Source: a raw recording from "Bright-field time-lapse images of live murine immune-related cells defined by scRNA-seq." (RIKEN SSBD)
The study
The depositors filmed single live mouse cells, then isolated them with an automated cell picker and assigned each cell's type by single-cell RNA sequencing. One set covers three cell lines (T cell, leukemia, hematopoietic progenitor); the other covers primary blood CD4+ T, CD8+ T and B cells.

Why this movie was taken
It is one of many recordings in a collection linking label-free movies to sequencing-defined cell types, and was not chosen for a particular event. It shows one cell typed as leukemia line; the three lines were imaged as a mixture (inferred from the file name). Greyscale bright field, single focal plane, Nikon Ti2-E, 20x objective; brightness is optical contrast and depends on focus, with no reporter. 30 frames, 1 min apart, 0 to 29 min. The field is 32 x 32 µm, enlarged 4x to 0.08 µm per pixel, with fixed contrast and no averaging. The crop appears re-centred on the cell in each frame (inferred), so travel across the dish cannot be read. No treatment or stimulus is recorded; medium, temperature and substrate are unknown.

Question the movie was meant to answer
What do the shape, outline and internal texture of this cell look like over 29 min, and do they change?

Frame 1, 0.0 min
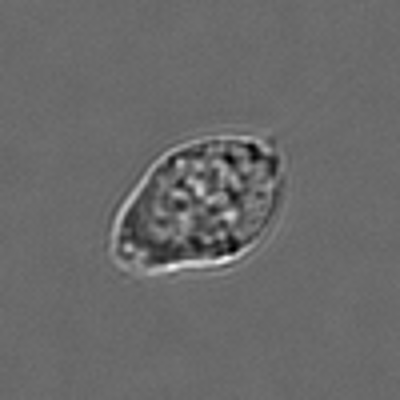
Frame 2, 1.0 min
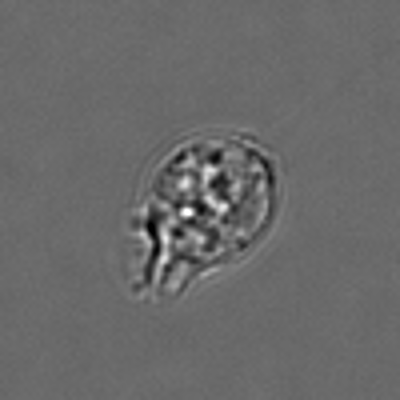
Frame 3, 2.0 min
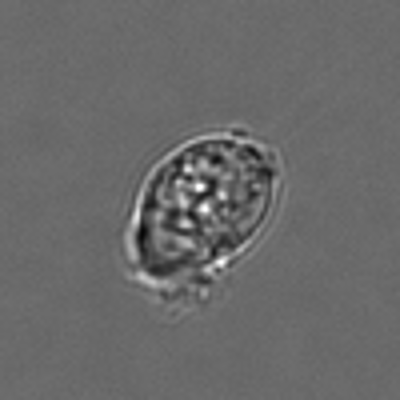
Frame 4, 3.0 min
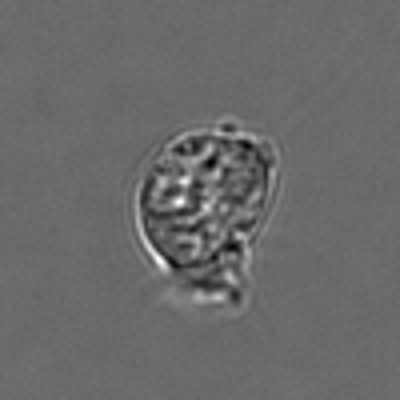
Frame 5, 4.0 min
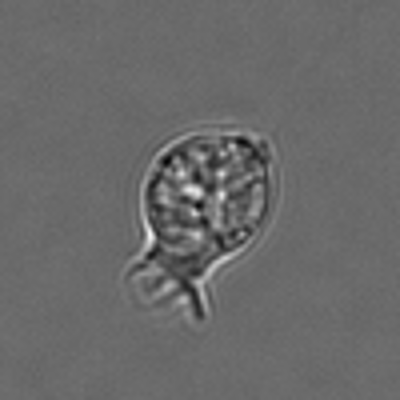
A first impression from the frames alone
Ruffling stays at one end but hops between corners. The frames show sheets, ribs or tufts almost always at the same end. Their site changes repeatedly: one corner at 12 min, the other at 14, the long axis at 15, the first corner at 16 and 20-21, the second at 25-26 and 29. The far end carries only small knobs, folds and lines. In motile leukocytes a long-lived polarity cue is known to confine short-lived actin assembly. Here the cue would set the end but not the exact site. Inference: a refractory or tension-based rule could make a recently used corner less likely to fire next, which would make the hopping non-random. One frame per minute cannot test the order.

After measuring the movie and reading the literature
Ruffles wander within one end of leukemia cell
In 28 of 30 frames one mouse leukemia cell shows ruffles at the end opposite a faint trailing line; their exact spot wanders, and neither avoidance nor reuse of the last spot holds up across four cells.

The tests that would settle mechanism (an actin or Rac reporter, sampling every few seconds, z-stacks) cannot be run on these data, and the test of site order came out against the proposed rule. What follows concerns four leukemia cells.

In the main cell, sheets, ribs and tufts form and vanish at the lower end in 28 of 30 frames by eye; the upper end carries small knobs. Background subtraction reveals a thin straight fibre leaving that upper end, which turns smoothly by about 40 degrees. Opposite it, the outline changes more per minute than at the rear in 24 to 27 of 29 intervals. Weaker measures exist: maximum extent favours the front in only 22 of 30 frames, and the rear outline makes excursions in 4 to 9 frames. By eye these are knobs, fibre and oval shape.

The site wanders by about 21 degrees SD, with eight steps over 30 degrees. Two reported 'first corner' events lie near the axis once its turning is removed, so some hopping is slow axis drift.

A refractory rule predicts that successive sites differ more than chance. In the main cell they are weakly similar (lag-1 about +0.3). In the other three leukemia cells the values are -0.13, +0.35 and -0.38. Two are positive and two negative, so I claim neither avoidance nor persistence. Weak alternation, or a rule working in seconds, would be missed.

Two of three other leukemia cells also protrude opposite a bulb, one only until about frame 21; the third protrudes broadly, reaching its sides. The single T-line cell stayed round, and the single progenitor-line cell had a roaming bulge. No difference between lines is claimed.

Could the data handling produce this? There is no projection or averaging. Re-centring removes travel but cannot put ruffles at one end. A single focal plane can hide sheets and cannot exclude rotation about the long axis. Bicubic enlargement adds no structure of this size. One frame per minute can make continuous sideways movement look like hopping. Restricting the site measure to a front arc limits its spread by design.

The best explanation is ordinary leukocyte polarity: a stable rear with a retraction fibre or tether and a permissive front. Fibre identity, actin and the polarity cue are inferred. The record reports none of this and no source paper was found. The nearest paper opened shows local Rac inhibition destabilising HL-60 fronts while backs stay insensitive. Ordered pseudopods in Dictyostelium and models with local memory and inhibition are also published, as are leukocyte sheet protrusions and spontaneous polarity in leukemic cells. Nothing beyond a label-free example in this line is left as new.

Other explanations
1) One lasting sheet carried round by rolling. Against: knobs and fibre stay at one pole and turn about 40 deg while 8 of 29 site steps exceed 30 deg; two protrusions coexist in frame 20; almost none in frames 12 and 25. Rotation about the long axis cannot be excluded in one plane; z-stacks needed. About 10%.
2) Tethered cell with a passively flapping end in flow. For: straight fibre. Against: sheets change number and form. Flow is not recorded, so untested. About 6%.
3) Focus or segmentation artefact. Against: outline visible throughout; front/rear result holds over 12 mask settings. Out-of-plane sheets may be missed. About 4%.
4) Refractory front (about a mechanism, compatible with the main explanation). Evidence at 1 min: 2 cells positive, 2 negative. About 5% for a strong rule at this scale; untested at seconds.

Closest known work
Nearest: PMC10553818 (passages read). HL-60 neutrophil-like cells; local negative feedback on Rac destabilises the front while backs are insensitive. It is essentially the reader's mechanism, shown by optogenetics. Differs in cell type and method; the passages read do not mention a trailing fibre. Left as new: only that this mouse line shows such a polar layout label-free; no new rule.
PMC2668753 (passages read): Dictyostelium split pseudopods at about 55 deg, alternating about 3 times more often than repeating. No consistent alternation here.
PMC3310873 (passages read): excitable-cortex model with local memory, a local inhibitor giving a refractory period, and global inhibition.
PMC5614560 (passages read): HL-60 leading-edge sheets and rosettes; resembles the sheets here.
PMC7010256 (passages read): human CLL cells polarise spontaneously with leading edge and uropod.
PMC2808253 (abstract only): T cells with actin-rich front and uropod.

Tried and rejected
All-angle site measure and free line search: pulled to the rear by the fibre and oval body, and line search locked onto ruffles; replaced by an upper-sector search and a +/-75 deg front arc. That arc builds in one-endedness, so the site statistics are not evidence for it. Front/rear maximum extent was weak (22 of 30). Alternation: not found. Persistence: found in the main cell, then rejected as a rule because other2 and other4 are negative. Lags 2-3 not significant. Arc widths 60, 90 and 105 deg and five axis definitions did not change the sign in the main cell. Bulb tracking in the other cells was automatic and approximate, and some of their frames are cut by the crop. Travel not measured because the crop is re-centred.

